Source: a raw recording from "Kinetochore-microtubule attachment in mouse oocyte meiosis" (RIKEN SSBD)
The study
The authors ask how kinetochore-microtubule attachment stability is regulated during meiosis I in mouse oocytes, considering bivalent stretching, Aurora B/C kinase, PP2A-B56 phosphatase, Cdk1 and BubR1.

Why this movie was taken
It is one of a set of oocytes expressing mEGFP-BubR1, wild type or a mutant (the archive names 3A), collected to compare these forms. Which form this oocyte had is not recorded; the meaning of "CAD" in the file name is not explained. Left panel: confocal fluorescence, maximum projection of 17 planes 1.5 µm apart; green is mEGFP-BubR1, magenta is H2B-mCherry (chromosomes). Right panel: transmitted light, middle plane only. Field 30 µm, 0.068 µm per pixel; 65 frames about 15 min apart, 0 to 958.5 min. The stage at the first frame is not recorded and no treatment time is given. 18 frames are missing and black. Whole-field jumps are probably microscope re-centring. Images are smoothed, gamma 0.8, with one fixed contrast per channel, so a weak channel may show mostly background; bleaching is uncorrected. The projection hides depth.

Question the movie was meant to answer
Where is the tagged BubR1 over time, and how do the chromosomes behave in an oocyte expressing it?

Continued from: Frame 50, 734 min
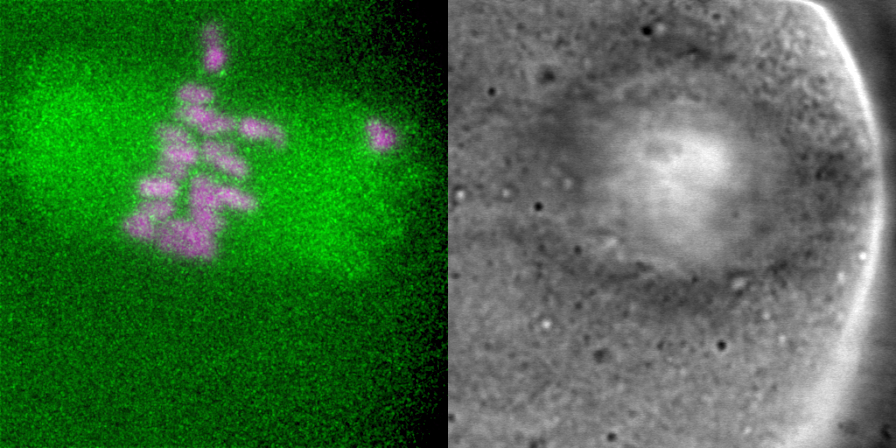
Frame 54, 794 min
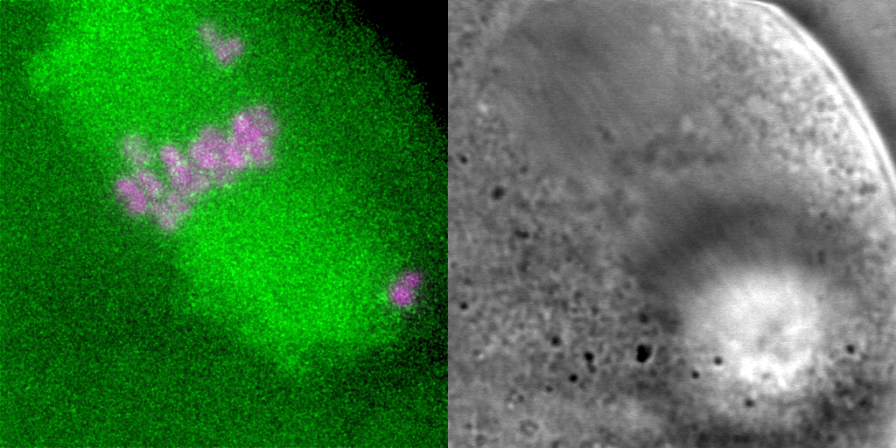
The egg is still in meiosis II without anaphase onset, but most of its chromosomes have tightened into a better-defined plate. The ragged column at 734 min narrowed by 764 min and is now a band about 11–13 µm long and 4–6 µm thick, probably through biorientation and a more edge-on view.

Alignment still fails for some chromosomes. The old outlier stays near the same pole, now about 16 µm from the plate, and a chromosome once beyond the plate's end now lies about 8 µm off the opposite face, outside the densest mEGFP-BubR1 haze. A third stood apart near the other end of the plate at 764 min but is close to it again now.

The spindle turned about 40° further in the same direction, mostly by 764 min, and now lies nearly parallel to the visible cortex. The sphere, which overlay the plate at 734 min, has emerged near the outlier's pole, so cytoplasmic movement or egg rolling may have accompanied the turn; loose anchoring remains possible. Diagonal striations in the organelle-poor zone align with the BubR1 lobes, supporting their identity as half-spindles.

The haze has brightened, so bleaching is not its main trend here, yet kinetochore foci remain unclear, even on the outliers; strong haze could mask weak ones.

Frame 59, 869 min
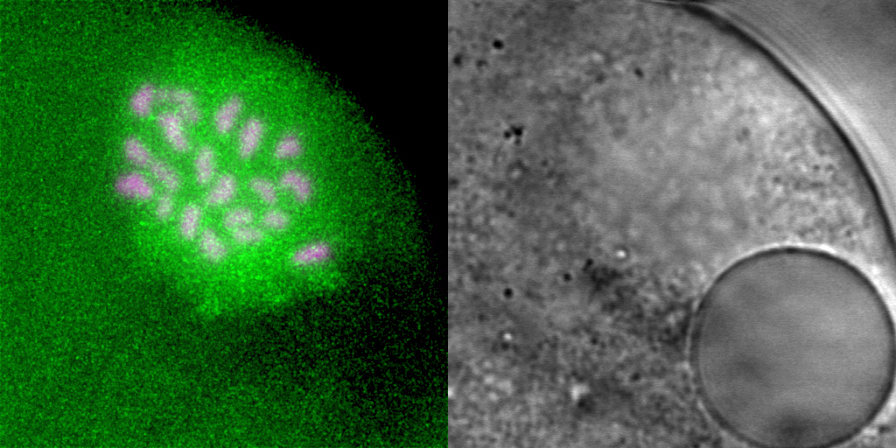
The egg is probably still held in meiosis II, with its spindle tilting so that the plate is now seen nearly face-on. At 809 min the plate was still edge-on, with three chromosomes off it: the two earlier outliers and another about 6 µm from its centre. By 839 min it had opened, and at 869 min about 20 separate bodies, counting the old outlier, spread over the view, most within 12–13 µm. The two mEGFP-BubR1 lobes have merged into a rounder zone, and the outlier's projected distance from the group's centre has fallen from about 16 to 9 µm. Tilt explains all three better than dispersal, although the outlier may also have moved inward. The sphere has come into focus, so egg rolling or a focus shift could contribute.

About 20 bodies fits a normal set of chromosomes with paired sisters, and argues against a completed sister split, but overlap prevents an exact count and this view could hide separation in depth. The chromosomes once off the plate may likewise still be misaligned.

Kinetochore BubR1 foci remain unclear even with the chromosomes spread apart, which weakens masking by crowding, though not by haze.

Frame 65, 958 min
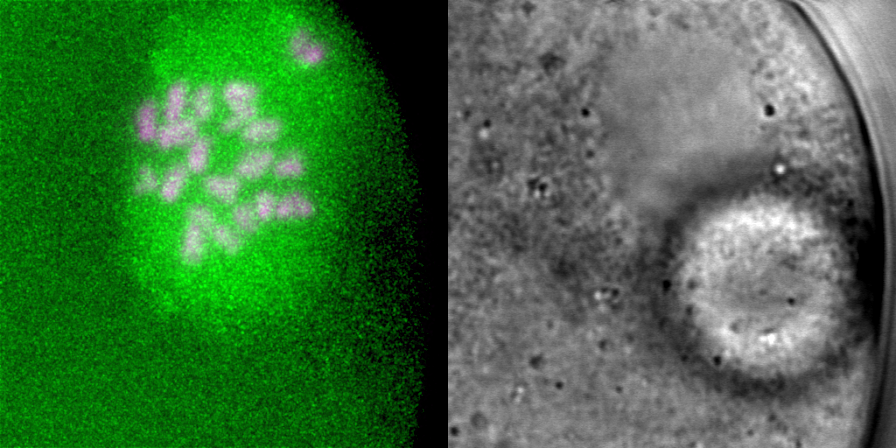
The egg is still in meiosis II with no anaphase by the last frame; its spindle has stayed steeply tilted, and one chromosome remains unaligned. About 20 bodies still fill a roughly 12 µm, near face-on plate, without splitting into two sets, as expected under Emi2 arrest.

The outlier first merged with the plate's edge, so it was either drawn inward or hidden by projection. A body there, probably the same one, then shifted edgewise in small steps, stood apart at 944 min and moved faster to about 10 µm from the group's centre by 958 min, roughly 90° around it from its 869 min position. A swinging spindle axis probably contributed, since mEGFP-BubR1 haze now extends toward it and on the opposite side. The sphere's defocus leaves egg rolling possible. A newly displaced chromosome is the alternative.

Kinetochore BubR1 foci remain unclear, even on the outlier. This form was visible at kinetochores early in both divisions and indistinct later, but neither its identity nor PP2A-B56 recruitment is established.

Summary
This oocyte began in prophase I with an intact nucleus and lost its envelope by 30 min. Condensed bivalents followed by 60 min and had separated by 75 min. Many became stretched from 150 min, with mEGFP-BubR1 foci at opposite tips, as expected when homologous kinetochores are pulled toward opposite poles while chiasmata hold. Alignment fluctuated: bivalents gathered by 210–225 min, spread by 255 min, and narrowed to 17 µm along the spindle axis by 285–300 min and 13 µm by 329 min, never forming a tight plate. Attachments were probably still being corrected.

Anaphase I began between 329 and 374 min, with a deep furrow by 374 min, though completion of cytokinesis was never seen. One chromosome set packed into a bar by 419 min, then dispersed from 464 min as condensed bodies, entering meiosis II without visible nuclear reformation. These congressed imperfectly by 614 min. No meiosis II anaphase appeared by 958 min, compatible with Emi2 arrest. One chromosome was repeatedly seen off the plate, and three were at 764 and 809 min. Spindle microtubules, Cdk1, Aurora B/C and PP2A were inferred or known from other work, not reported here.

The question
The movie answers this partly. BubR1 location is fairly clear: kinetochore foci appeared by 60 min, stayed nearly constant from 75 to 225 min even on bioriented-looking bivalents, lost about a third of their brightness by 329 min, and were absent at 374–419 min. They returned by 449 min, peaked at 479–494 min and faded into noise by about 600 min; later haze could hide weak foci. Diffuse BubR1 strengthened around probable spindles, but could partly reflect expression and organelle exclusion.

Chromosomes could biorient and divide, with unstable alignment in meiosis I and outliers in meiosis II. Two other oocytes of the set, also of unrecorded form, gained foci and lost them by anaphase I, one mostly before it; a third showed only a few faint foci. Without known forms or an attachment assay, these behaviours cannot be attributed to BubR1 and do not reveal PP2A-B56 recruitment.

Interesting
1. Anaphase I began without a tight plate visible by 329 min, and the furrow divided two broad lobes. Meiosis I tolerates rare misaligned bivalents in other oocytes (PMC3898714), and a spindle lying along the cortex can divide almost symmetrically (PMC6168559). Confidence is high for loose alignment, moderate for an unusually large polar body. Test with whole-cell, tubulin-labelled imaging at 2-min intervals, Mad2 and securin reporters, and measured daughter volumes.

2. BubR1 returned by 449 min while chromosomes were still packed, before they dispersed; another oocyte of the set showed the same order. Checkpoint signalling may resume before a new spindle pulls chromosomes apart. Confidence in the order is high, in the cause low. Test with Mps1 inhibition after anaphase I, tubulin and a Cdk1 sensor.

3. The meiosis II spindle turned about 90° relative to the visible cortex between 659 and 734 min and about 40° further by 794 min, while one chromosome stayed near the same pole without clear BubR1. Anchoring may be weak, but the neighbouring sphere also crossed the spindle, so egg rolling or cytoplasmic flow is not excluded. That chromosome may hold a one-sided attachment. Confidence is high for the apparent turn and low for its cause. Test with 3D tubulin and actin imaging, then cold-stable microtubule and Mad2 staining.

